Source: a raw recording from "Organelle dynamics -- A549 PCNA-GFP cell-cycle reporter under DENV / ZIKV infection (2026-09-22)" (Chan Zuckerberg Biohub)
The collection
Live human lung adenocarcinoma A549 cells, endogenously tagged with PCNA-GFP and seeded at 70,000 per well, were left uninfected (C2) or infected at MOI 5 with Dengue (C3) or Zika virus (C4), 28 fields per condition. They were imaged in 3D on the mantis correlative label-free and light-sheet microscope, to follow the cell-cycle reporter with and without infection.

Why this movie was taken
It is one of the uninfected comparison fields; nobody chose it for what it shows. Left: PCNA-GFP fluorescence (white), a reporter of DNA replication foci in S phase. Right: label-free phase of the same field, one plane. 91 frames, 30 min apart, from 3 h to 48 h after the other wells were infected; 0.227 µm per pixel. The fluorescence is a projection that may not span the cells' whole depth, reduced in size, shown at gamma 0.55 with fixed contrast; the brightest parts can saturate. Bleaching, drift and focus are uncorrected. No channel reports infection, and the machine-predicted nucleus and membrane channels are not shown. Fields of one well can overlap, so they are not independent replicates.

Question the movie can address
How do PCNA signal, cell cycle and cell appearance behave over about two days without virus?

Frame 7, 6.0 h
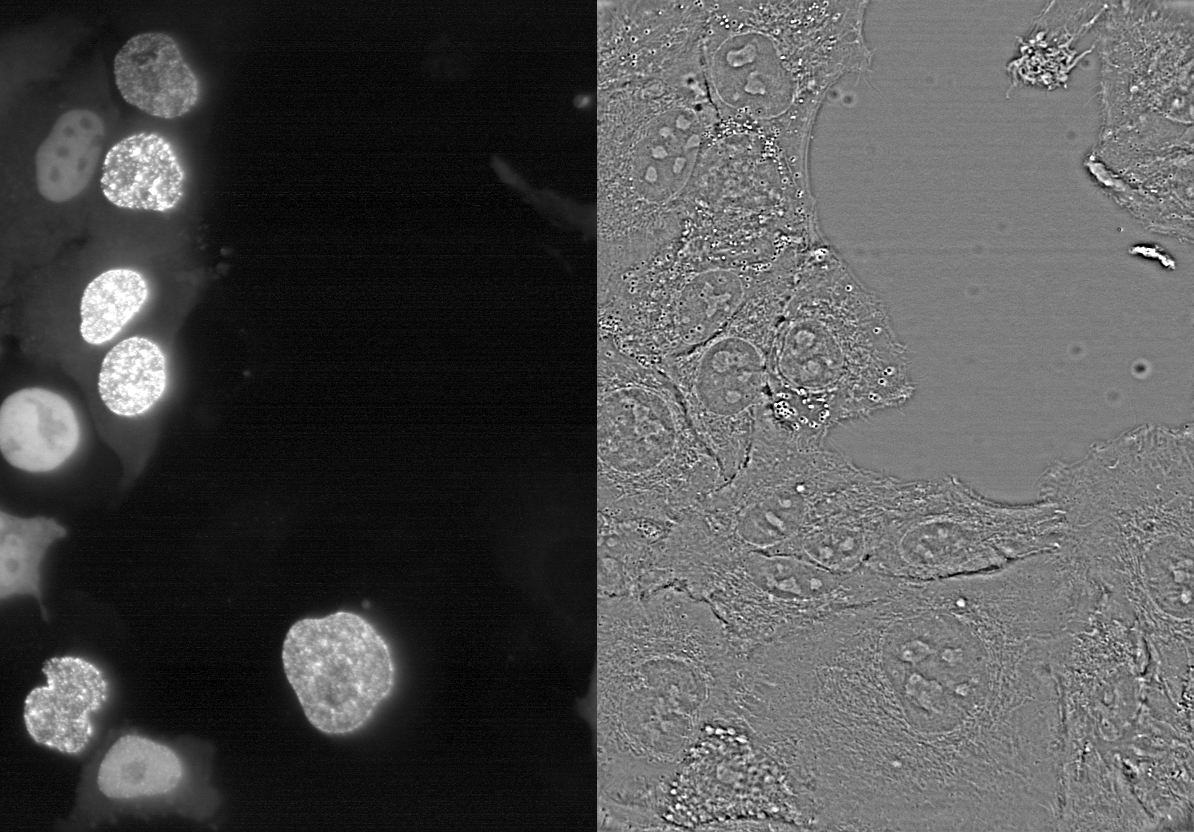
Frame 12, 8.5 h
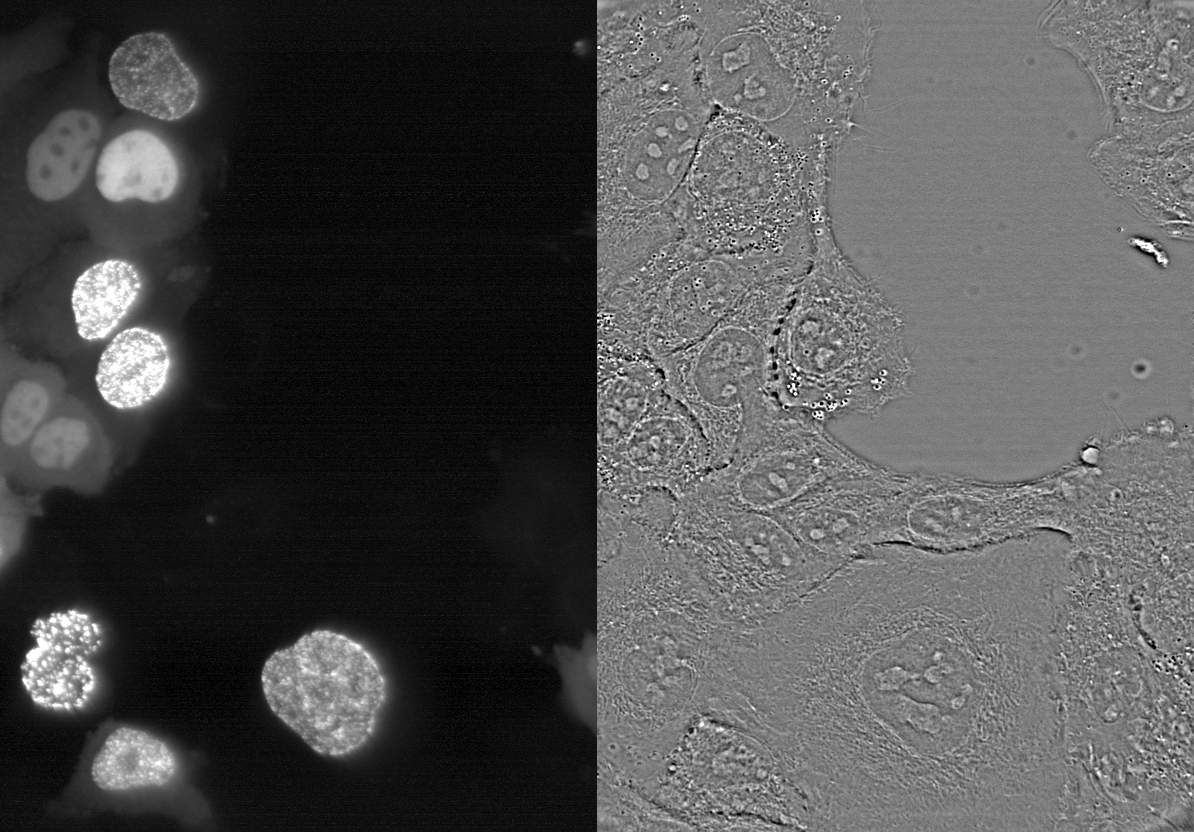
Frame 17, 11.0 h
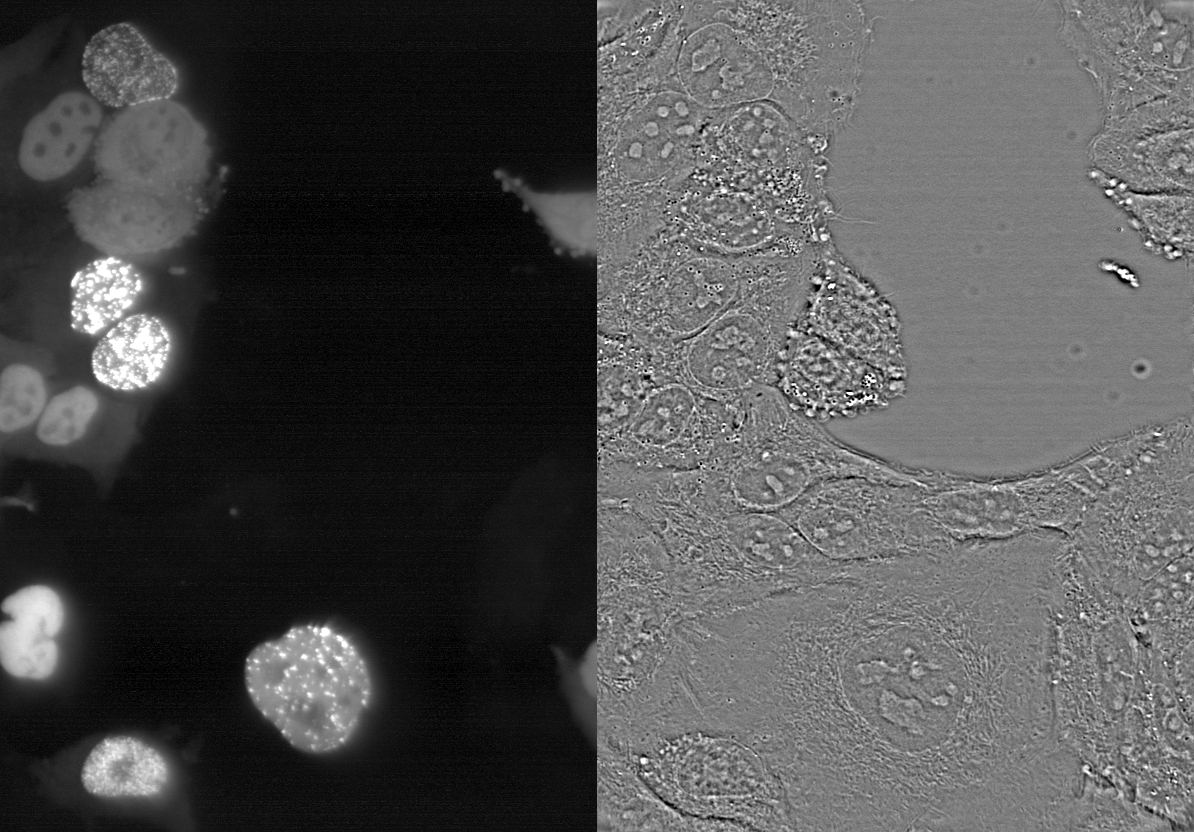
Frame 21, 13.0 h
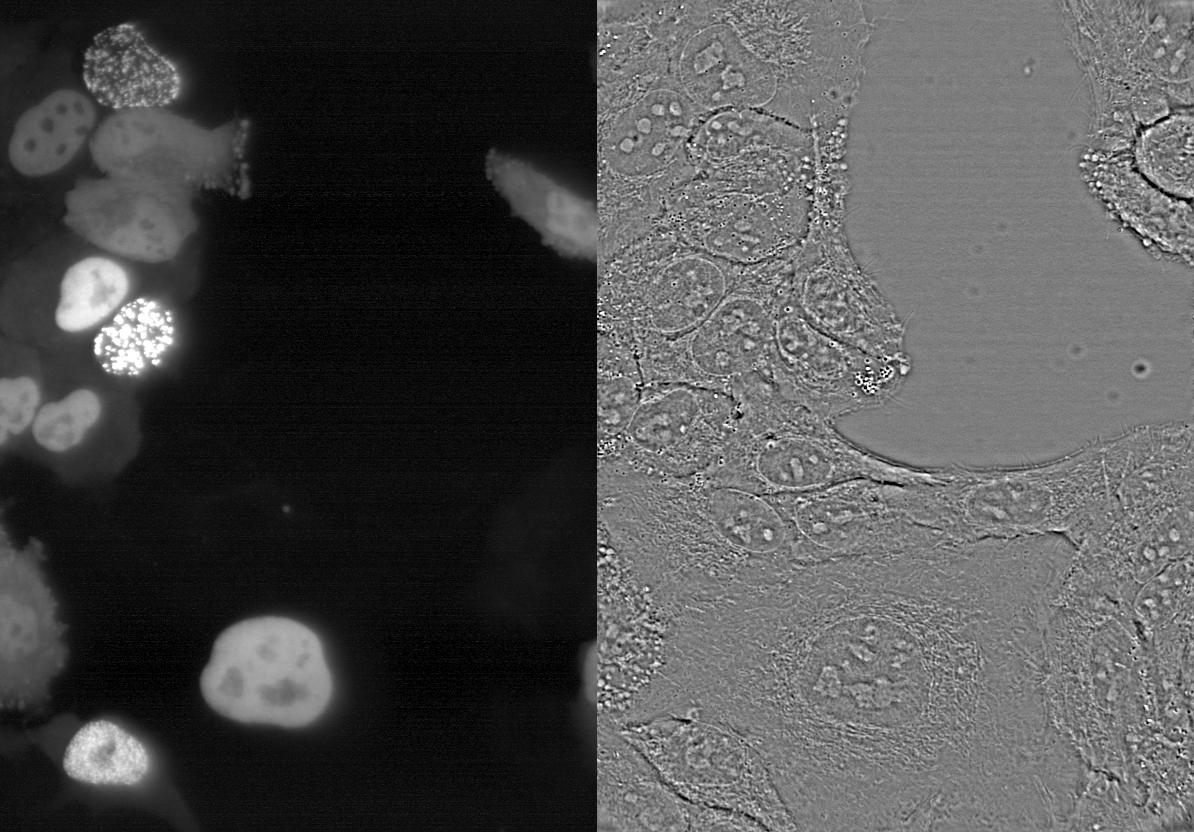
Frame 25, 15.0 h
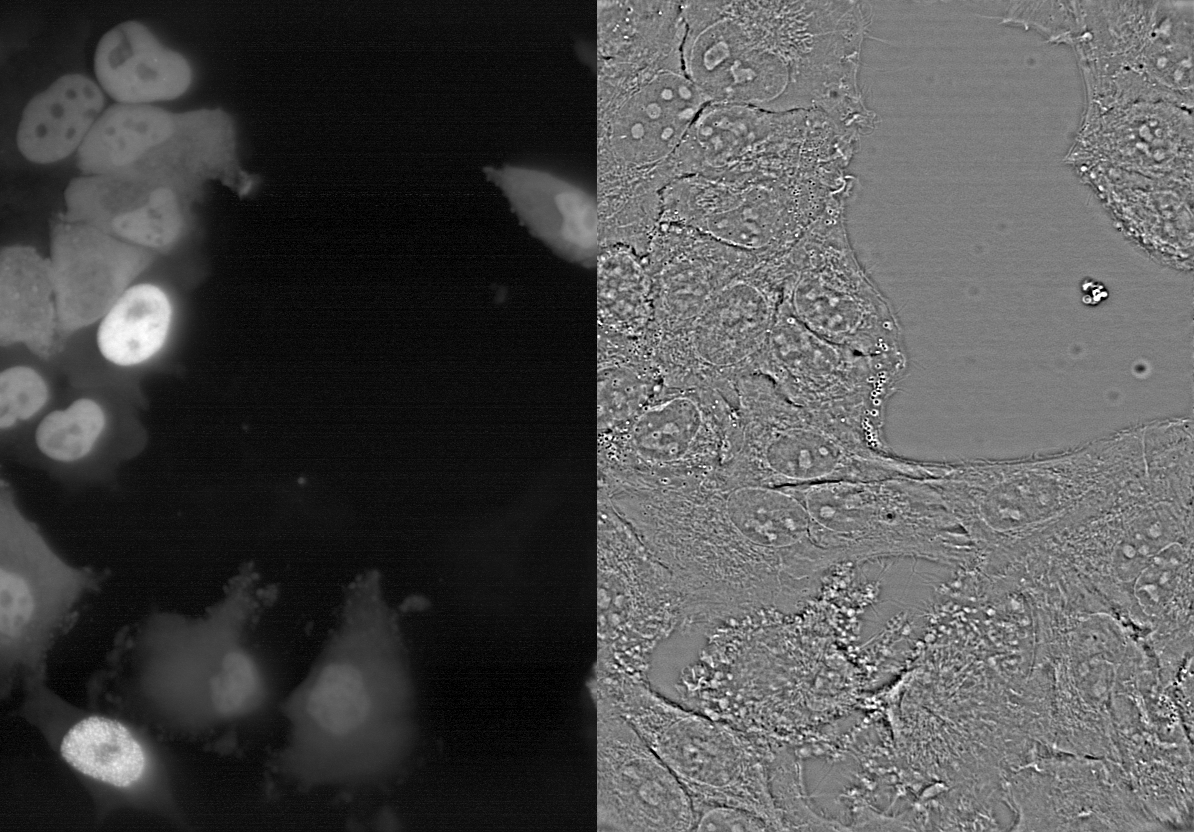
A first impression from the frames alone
A nucleus loads PCNA gradually, carries foci for almost 30 h, loses them by fading, then neither divides nor re-enters S. Seen: sparse foci build up from about 6 to 8 h, coarsen slightly near 17 h, return to fine speckle as the nucleus enlarges, and fade out by about 37 h. The coarse late-S clusters and rapid collapse seen in the other nuclei never appear, and there is no mitosis by 48 h. Eight other complete S phases here took about 13 to 17 h. Known: PCNA also loads at repair and stalled-fork sites, so prolonged fine foci need not mean normal replication. Inference: very slow or under-licensed replication, re-replication, or repair loading, followed by arrest. The cell was thick and granular at 3 h and flattened as foci appeared, so it may have been stressed before S began.

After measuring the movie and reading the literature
Slow DNA copying that fades without finishing
In one uninfected cell, the spots that mark DNA copying built up slowly, lasted about a day and faded away without the usual bright final stage, and the cell had not divided by the end of the movie.

One of 46 scored S-phase exits in six movies, an uninfected A549 nucleus near the bottom of this field, ended by fading. What the cell was doing biochemically is untested: DNA content, EdU, damage markers and raw stacks are unavailable.

The nucleus was smooth at about 4 h, in a cell whose phase image was granular and blebby. Specks appeared by 6.5 h and multiplied until 9 h. The nucleus then carried fine foci, with a dip at 15-16 h and a second, weaker hump at 20 h. From 24 h they thinned smoothly, nearly gone by 31 h and fully by about 36 h: about 24 h of clear foci, 29 h with traces.

Shape, more than length, sets it apart. In 37 other exits scored by rule, texture ended in a burst (CV 0.24-0.40) that vanished within 0.5-2 h. Eight more, followed by eye after their tracks broke, did the same. The target never exceeded 0.137, early on. Length is weaker evidence: 13 complete S phases lasted 13.5-16.5 h, and at the same threshold the target gives 17.5 h. Its loading time is at the top of the normal range, not beyond it, and its nuclear growth is ordinary.

It did not divide in the 12 h after its last speck. In 25 other cells mitosis came 1.5-5.5 h after exit; 12 more were followed only 2-7 h and say nothing about arrest. Late frames are blurred and overlapped, so renewed fine foci after about 44 h cannot be excluded.

Could the projection have made this? Blurring real late-S frames, or doubling their diffuse signal, left the late rise visible at about twice mid-S texture or more, and the target's edges were as sharp as its neighbours' to 33 h. A late stage outside the projected depth is unlikely but not excluded.

The best reading, at about 0.5, is slow, stressed replication that faded before the late programme, followed by non-division. Completed replication with disordered timing and then arrest, re-replication from a G2-like state (its starting PCNA was high), and repair loading remain open.

The record has no paper. The nearest work is Barr 2017, which defines S exit by a spike shown by all cells and reports long S with G2 arrest after aphidicolin and premature exit after Cdt2 loss. Endogenous stress also slows S. What is left as new is one undrugged cell that exits without the spike: a well-measured rarity, not a mechanism.

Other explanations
1. Full replication with overlapping early and late domains, then G2 arrest. For: normal nuclear growth. Against: 0 of 45 other exits look so. About 0.17.
2. Re-replication or endoreplication from a G2-like cell. For: pre-foci mean PCNA 0.37 exceeds the nine other unclipped pre-S nuclei (0.14-0.31). Against: expression varies, pre-foci area is in the G1 range, no earlier cycle was filmed. About 0.13.
3. Repair or fork-stall loading with little synthesis. For: fine foci, stressed look. Against: area and PCNA rise as in S. About 0.10.
4. Optical or projection loss of a late stage, or foci diluted by diffuse PCNA. Control: late-S frames of three nuclei in this movie blurred by up to 2 px keep CV 0.128-0.169 (mid-S 0.056-0.077); with diffuse signal doubled 0.127-0.167; both with 1 px blur 0.100-0.133, still about 2-3 times mid-S. The target falls without a rise (0.104, 0.062, 0.042 at frames 37, 49, 61). Target edge width of 4.8-6.2 px to 33 h matches neighbours; no saturation. A late stage lying outside the projected depth remains possible. About 0.07.
5. Tracking error: position is continuous for all frames. About 0.01.

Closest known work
NEAREST: PMC5364389 (passages read), Barr 2017, RPE1 mRuby-PCNA. It defines S/G2 by a sharp spike of PCNA foci 'exhibited by all cells undergoing S-phase', then rapid disassembly. Low-dose aphidicolin gives longer S and p53/p21-dependent G2 arrest; Cdt2 depletion gives longer, interrupted S and premature S exit with p21. Same: long S, early exit or arrest. Left as new: one undrugged cell whose foci fade without the spike.
PMC6436092 (passages read): stochastic endogenous stress lowers CDK2 and DNA synthesis; cells released from quiescence have prolonged S. Differs: MCF10A, population shift, no spike-less exit in the passages read.
PMC5464964 (passages read): endogenous PCNA reporter; PCNA loss marks quiescence. Differs: target keeps PCNA.
PMC11765805 (passages read): hydroxyurea strips PCNA from foci within minutes; differs from persistence over a day.
PMC10338338 (passages read): after CDK4/6 or mitogen loss, cells exit to a G0-like 4N state. Same: no mitosis after S. Differs: perturbed; fading foci not described.
PMC5647392 (passages read): Cdk2 loss delays S/G2 after DNA damage and hastens exit. Differs: induced damage.
PMC3447815 (abstract only): normal early, mid and late PCNA patterns live.

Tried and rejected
- First automatic track jumped to neighbours; discarded.
- CV>0.065 flagged G1/G2 nuclei with nucleolar edges as long S; a check showed other4 1 and 6 and other3 11 are smooth throughout, other4 5 enters S only late, and other3 6 is a normal S, mitosis, then daughters.
- Selection bias: the exit rule could miss fading exits, so all 68 textured runs were listed. Besides the target the only low-peak exit is other3/11, a smooth nucleus. Of the broken tracks, 8 could be followed to exit and all show coarse clusters; other3/16 reaches clusters near the end. Remaining broken, edge-clipped or end-of-movie runs stay unscored.
- Field overlap by phase correlation showed no convincing shift, without a positive control; the 45 may include repeated cells if fields overlap.

